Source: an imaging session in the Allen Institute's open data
# Ten dry trials and a fading neuron: motor cortex in a task it could hardly lose

A mouse spent 22 minutes pulling a water spout towards its mouth with the activity of one neuron in its motor cortex. It succeeded on all 151 completed trials, but the circuit behind that perfect score did not stay the same.

For ten trials early on, the spout arrived dry. The mouse cut its licking short at once, yet the controlling neuron was about as active after a dry lick as after a drink. At the start of the following trials, a brief burst shared by four cells was nearly twice its usual size, though it also swelled later with water flowing. Late in the session the controlling neuron largely stopped working for the spout. Its strongest activity now came after the mouse had finished drinking. Rewards kept coming, because the cell's resting glow was enough to move the motor.

All of this comes from 29 hand-picked cells in one mouse on one day. Findings from other work are attributed, and the mechanisms offered are interpretations.

## The circuit and the task

The cells lay about 125 µm deep in primary motor cortex, near the top of layer 2/3. Neurons here excite one another, receive sensory and long-range input, and feed the deeper layers that send commands out of the cortex. The head-fixed mouse, a 15-week-old male, carried the calcium indicator jRGECO1a under the Thy1 promoter, which labels mainly excitatory pyramidal neurons (Dana and colleagues, 2018). The signals are presumed to come from such cells, although the records do not name the colour imaged and list an unspecified brainstem injection. Activity is given as the percentage rise in fluorescence above the rest between trials, an indirect measure of firing.

One cell, the conditioned neuron, controlled the spout. Each trial began with the spout withdrawing, followed 0.18 s later by a tone. Whenever the neuron's brightness exceeded a fixed threshold, the spout stepped forward, faster the brighter the cell, with a delay of about 0.45 s. Nine steps, about 6 mm, brought it into position, and a lick then released water. The mouse had 10 s to get it there. The next trial could not begin until the neuron had briefly dropped below threshold. The cell's trace alone typically predicts the spout's arrival to within 0.2 s, confirming that it was in control.

In a larger study of this task, mice roughly doubled the conditioned neuron's activity within 40 trials while most neighbours changed little (Daie and colleagues, 2026, preprint). No such gradual rise happened here. The first trial took 8.4 s, but the next 19 took a median of only 2.0 s, and the neuron showed no upward trend over trials 2–40.

## Six cells divide up the trial

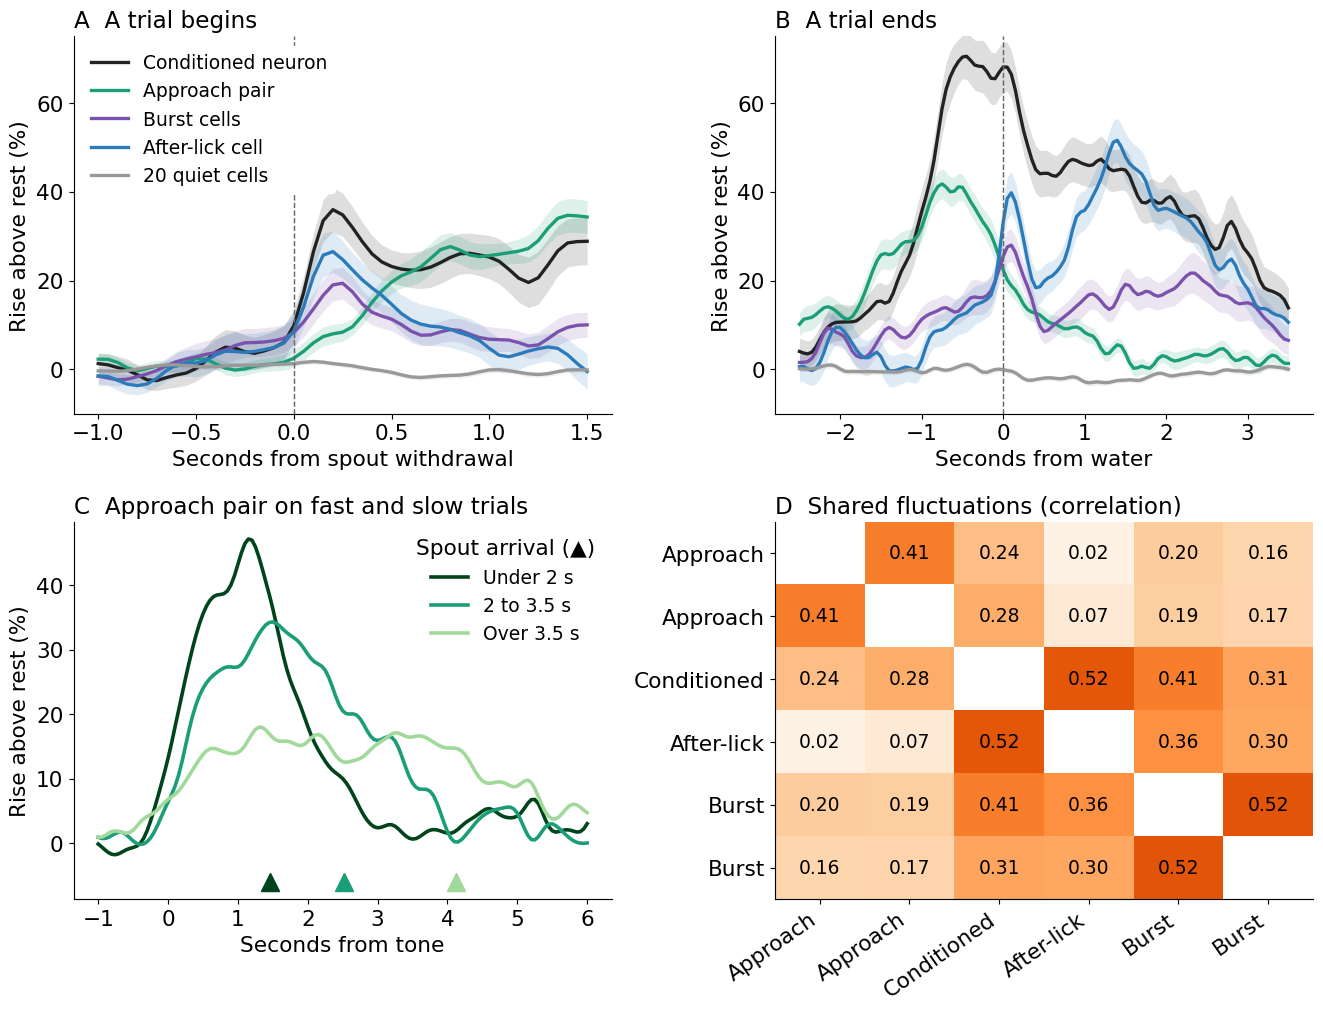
*Figure 1. A, B: average activity on watered trials 2–80; shading is the standard error. C: the approach pair on trials 2–93, grouped by how soon the spout arrived. D: correlations that remain once the usual responses to the trial and to licking are removed.*

About nine of the 29 cells became reliably more active at some point in the trial. Three did so only modestly, as the tongue met the water. The other six had strong patterns that repeated closely between odd and even trials (correlations of 0.87 to 0.99).

Two of them, the approach pair, came on after the tone, stayed active while the spout travelled, and fell away as it arrived. In the first 80 trials they stood 36% above rest shortly before arrival and only 5% above rest a second or two after the water. Two burst cells marked the boundaries of the trial, with one brief peak at its start and another when the tongue collected the water. A fifth, the after-lick cell, shared both peaks and then gave its largest response as drinking ended. The conditioned neuron did some of everything. It burst at the start, averaged 51% shortly before arrival with a peak near 70%, and was still at 43% after the water. That climb is partly built in, since high activity is what brings the spout.

The opening burst involved four cells: the two burst cells, the after-lick cell and the conditioned neuron. It averaged 18–29% over the session and reached half height about 0.1 s after the spout began to withdraw, slightly ahead of the tone. Its first trigger is therefore probably the sound or touch of the retreating spout, or the mouse's reaction to it.

Most of the remaining 20 cells dimmed slightly in the second after the water, by about 3% on average. Local inhibition could do this, but so could a dip in the glow of surrounding fibres, a change in blood volume or a small movement of the brain.

## The conditioned neuron belongs to two groups

Cells also fluctuated together in ways that trial timing and licks did not explain. For a typical pair this leftover correlation was only 0.05. Among the six it was strong and uneven. The two burst cells correlated at 0.52 and the approach pair at 0.41, while correlations between the two pairs were 0.16 to 0.20.

The conditioned neuron was tied to both sides. It correlated at 0.52 with the after-lick cell, at 0.31 and 0.41 with the burst cells, and at 0.24 and 0.28 with the approach pair. Yet the after-lick cell and the approach pair were almost independent of each other (0.02 and 0.07). A single wave of arousal lifting every cell would not give this pattern. Nor were these duplicate views of one cell, since their frame-to-frame noise was essentially independent, and the correlations hardly changed when the signal common to the quiet cells was removed.

The simplest reading is that the conditioned neuron receives at least two streams of input, one tied to waiting for the spout and the other to abrupt events and the end of drinking. The correlations cannot say whether the cells are connected or just share inputs, and each stream could reflect a body movement that went unmeasured.

## The approach pair forecasts a fast trial

The approach pair had no direct control over the spout, but its activity in the first second foretold how the trial would go (Figure 1C). Over trials 2–93, the spout arrived in a median of 2.1 s on the third of trials when the pair started strongest, and in 3.5 s on the third when it started weakest. The correlation with arrival time was −0.45 after allowing for slow drift. The quiet cells made no such forecast (−0.06).

The pair was not simply sensing the spout move. Its fluctuations coincided with those of the conditioned neuron to within about one imaging frame, whereas a response to the spout would have trailed by nearly half a second. But its forecast came largely from that partnership. Allowing for the conditioned neuron's own early brightness and the steps already taken left a marginal correlation of about −0.2, and none in the last 55 trials.

The pair probably reflects a shared drive, such as effort, expectation or a preparatory posture, that varies from trial to trial and also reaches the conditioned neuron. There is no good evidence that the pair itself excites that neuron, whose next moments it predicted only weakly (under 0.2, not significant).

## The tongue registers missing water more clearly than these cells do

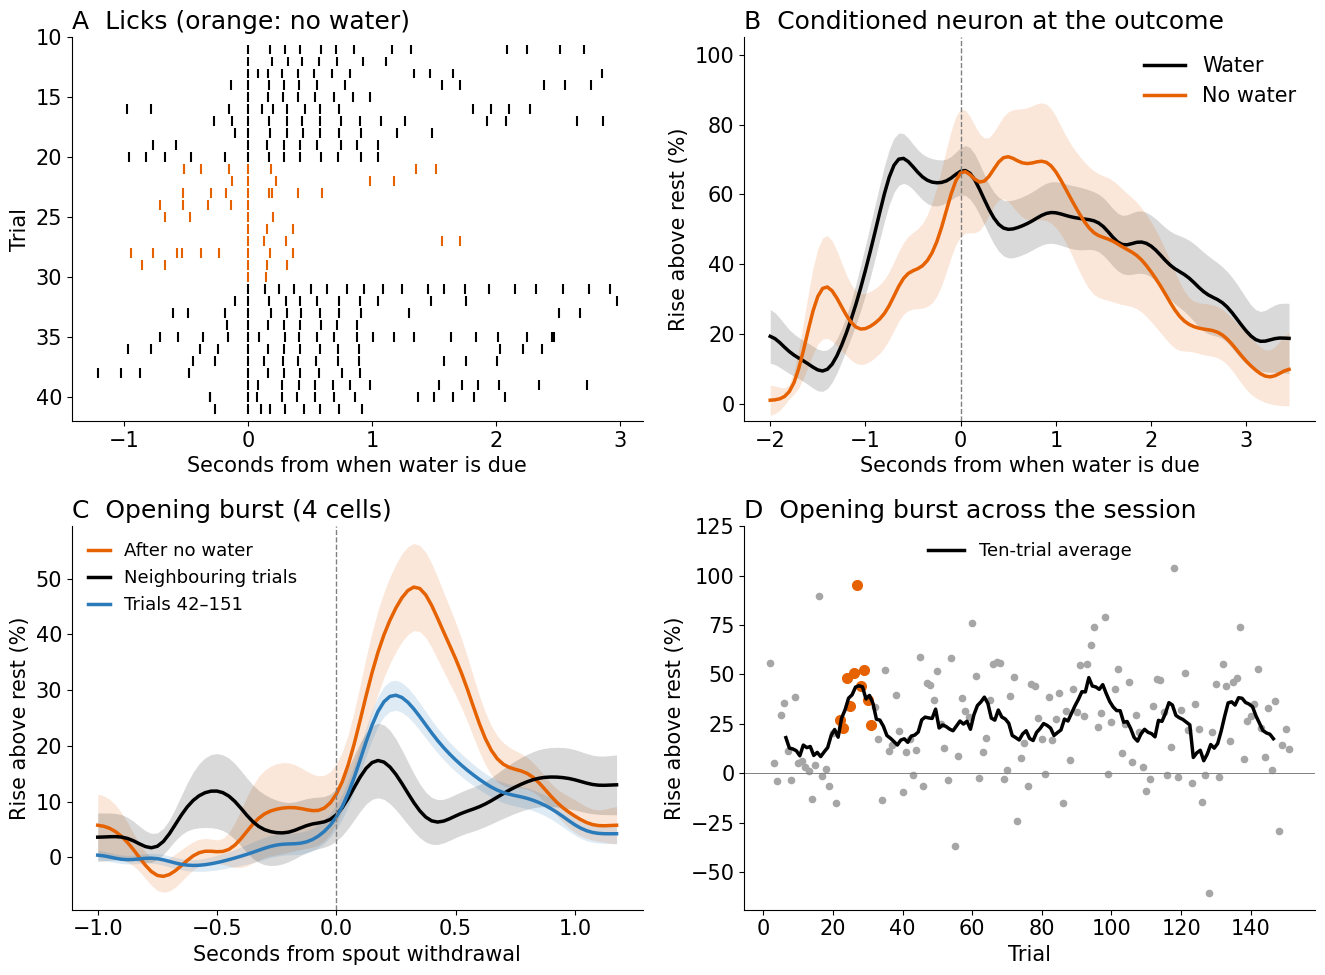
*Figure 2. A, B: the ten dry trials and the watered trials on either side. In C and D, orange marks trials that followed a dry one.*

On trials 21 to 30 the spout moved as usual but the valve stayed shut. The mouse noticed on the first occasion, pausing after one further lick. Across the block it made 2.2 licks in the three seconds after water was due, against about 10 on the neighbouring trials. When water returned it made 18. Licking ahead of the spout's arrival continued at about two licks per trial, so the mouse had not given up.

The conditioned neuron's long tail of activity looks like a response to reward, but it needed neither water nor sustained licking. Between 0.7 and 2 s after the triggering lick it stood at 56% on dry trials and 51% on neighbouring watered ones, although ten trials could hide a difference of 30 percentage points. The after-lick cell also kept its response (42% against 31%).

No cell gave a convincing burst of its own for missing water. The after-lick cell was more active in the first 0.7 s of a dry outcome, as expected if licking simply stopped sooner. One otherwise quiet cell dimmed in that same interval, by about 12 points relative to watered trials.

This agrees with work on reaching, in which layer 2/3 neurons of motor cortex reported whether a movement had succeeded and not whether food followed (Levy and colleagues, 2020, as described by Lee and colleagues, 2022). Here the action still succeeded on dry trials. The activity that followed probably belongs to finishing the action, or to the movements that come after it.

## The opening burst swells after missing water, but not only then

The opening burst of the four cells averaged 44% on the ten trials that followed a dry outcome, against 8% on the ten before and 16% on the ten after. Those neighbours were unusually weak, however. Across all other trials the burst averaged 24%, so the swell was about 1.8-fold (p = 0.02, treating trials as independent).

All four cells took part, while the quiet cells changed by only about three points, so the whole image was not simply brightening. The enlarged burst also peaked later, about 0.3 s after withdrawal, so the extra activity may be a response to the tone.

The burst could grow without any missing water (Figure 2D). It reached 48% on trials 89–98, which spanned a change of focus, and 38% on trials 132–141. In the two burst cells it doubled over the session, from 16% on watered trials 2–80 to 32% in the last 55.

A bigger start did not make a better trial. Before, during and after the dry spell, the conditioned neuron's activity just before arrival was 53%, 29% and 55%, and the approach pair's was 44%, 21% and 28%. Median arrival time went from 2.1 s to 2.9 s and then 2.5 s. These declines are only suggestive, since swings as large occurred in 7–10% of other stretches.

One guess is that missing water makes the circuit more reactive to the next cue. Noradrenaline, not measured here, is a candidate, because locus coeruleus neurons that project to cortex carry signals about errors in predicted reward (Su and colleagues, 2026).

A plainer rival is that a mouse with nothing to drink sits still for longer and then startles more. The pause since the last lick was indeed longer after dry trials, 4.1 s against about 3.1 s. Allowing for that and for the gap between trials halved the effect and left it statistically uncertain, although pauses did not predict bursts later in the session. One dry block cannot separate a memory of the last trial from a passing change of state.

## The conditioned neuron fades while success stays perfect

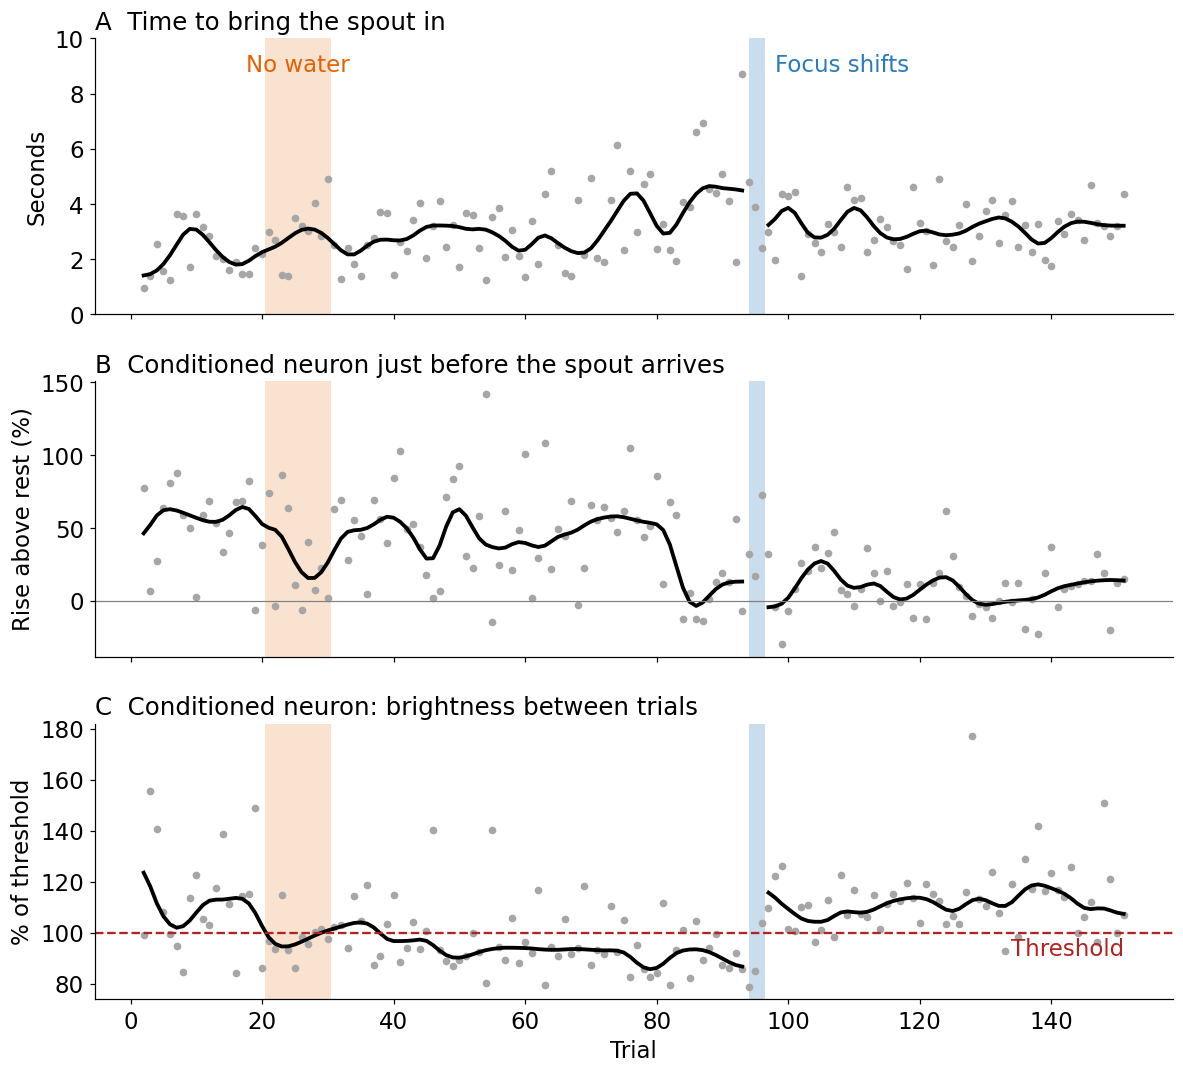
*Figure 3. Dots are single trials and lines are running trends. The spout moves whenever the neuron is brighter than the threshold in C.*

The median trial had already slowed to 3.2 s by trials 61–80, as the conditioned neuron's resting brightness slid below threshold. Then its climb before arrival collapsed. It averaged 15% on trials 81–93, down from 51%, and the median trial took 4.1 s. Arrival time improved to about 3.1 s for the last 55 trials. That looks like renewed effort, but the climb stayed at only 10%.

The recovery was most likely optical. Around trials 94–96 the microscope's depth reading, logged only briefly, showed an error that then shrank to zero, apparently as the focus was corrected. Eleven cells became more than 5% brighter and seven more than 5% dimmer, as expected when the focus moves through cell bodies. The conditioned neuron's resting brightness went from 7% below the threshold to 13% above it. From then on, its signal between trials would alone have delivered the spout in about 3.7 s. Without the gain in brightness, the late trials would have taken an estimated 4.5 to 5 s, no better than during the slump.

Poor focus may have contributed to the slump, but refocusing did not reverse the loss. Comparing trials 2–80 with the last 55, the neuron's sustained activity about a second after the tone fell from 25% to 1%, while its opening burst fell only from 31% to 22%. The approach pair weakened less, from 29% to 24% after the tone and from 36% to 21% before arrival. Its leftover correlation with the conditioned neuron was unchanged, at about 0.27. The cell was still visible and still linked to its partners, but barely joined them during the wait.

The task had been lenient all along. At every stage, the signal between trials, noise included, would have brought the spout in within the time limit. Even in the early trials, the neuron was active for so much of the cycle that starting a trial at a random moment would have worked about as well as starting at the tone. Its activity roughly halved the wait in the middle of the session, from an estimated 5.4 s to 2.6 s, but was never needed for success.

Waning thirst is one possible reason for the fade. The share of trials with licking ahead of arrival fell from 83% in the first 80 to 35% in the last 55. Licks per reward fell from a median of 12 in the first 20 trials to 5, although most of that drop came while the climb was intact, and licking did not predict the climb from trial to trial. A less eager mouse may have dropped a preparatory movement that drove the cell, at little cost.

## What remains is activity after the last lick

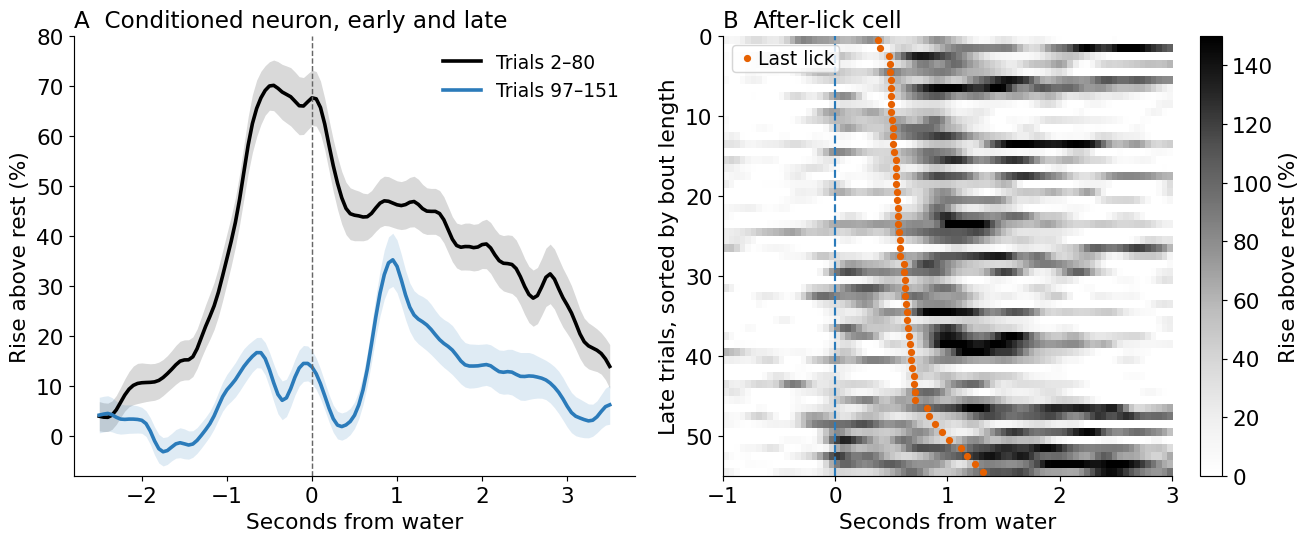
*Figure 4. A: the conditioned neuron on watered trials, early and late in the session. B: the after-lick cell on each of the last 55 trials.*

The circuit did not wind down uniformly. The after-lick cell's response 0.7–2 s after water grew from 25% in the first 20 trials to 59% in the last 55, mostly before the focus changed. The conditioned neuron's activity in that window halved, from 43% in the first 80 trials to 21%. Even so, its highest peak now came about a second after the water, too late to earn anything.

Both cells were timed partly by the end of drinking. In the late trials the conditioned neuron peaked 0.35 s after the last lick of the bout and the after-lick cell 0.45 s after it. Their activity stepped up across that last lick by 31 and 42 percentage points. Had the bout lengths been swapped between trials, the steps would have been only 22 and 29 points. The evidence is firmer for the after-lick cell. For the conditioned neuron, and for both cells in the first 80 trials, it depends on how long a pause is taken to end a bout.

Purkinje cells in the cerebellum change their firing ahead of the end of a licking bout (Gaffield and colleagues, 2022). These two cortical cells rise mostly afterwards, so they are unlikely to be issuing the command to stop. They more probably accompany whatever comes next, such as closing the mouth, swallowing or resettling the forelimbs.

For the conditioned neuron this activity carried a cost. The longer it stayed bright after the water, the longer the next trial was held back (correlation 0.81), as the rules of the task dictate. Yet it outlasted the activity that earned rewards, which suggests it is tied to the mouse's ordinary routine of movement.

## What the session leaves open

Licking was the only movement available for comparison, so posture and arousal could not be tested. Sideways brain motion was mostly under a micrometre and accounted for 4–16% of the variation in the six main cells. It was sampled only about once a second, and the signals include light from surrounding fibres. The cells were chosen by eye, so their proportions are not a census of the layer.

Within those limits, one neuron's activity came apart into three components. A brief opening burst waxed and waned, with one swell after missing water. A sustained climb moved the spout and then faded. A late response followed the action whether or not water came. The success rate reflected none of these changes.

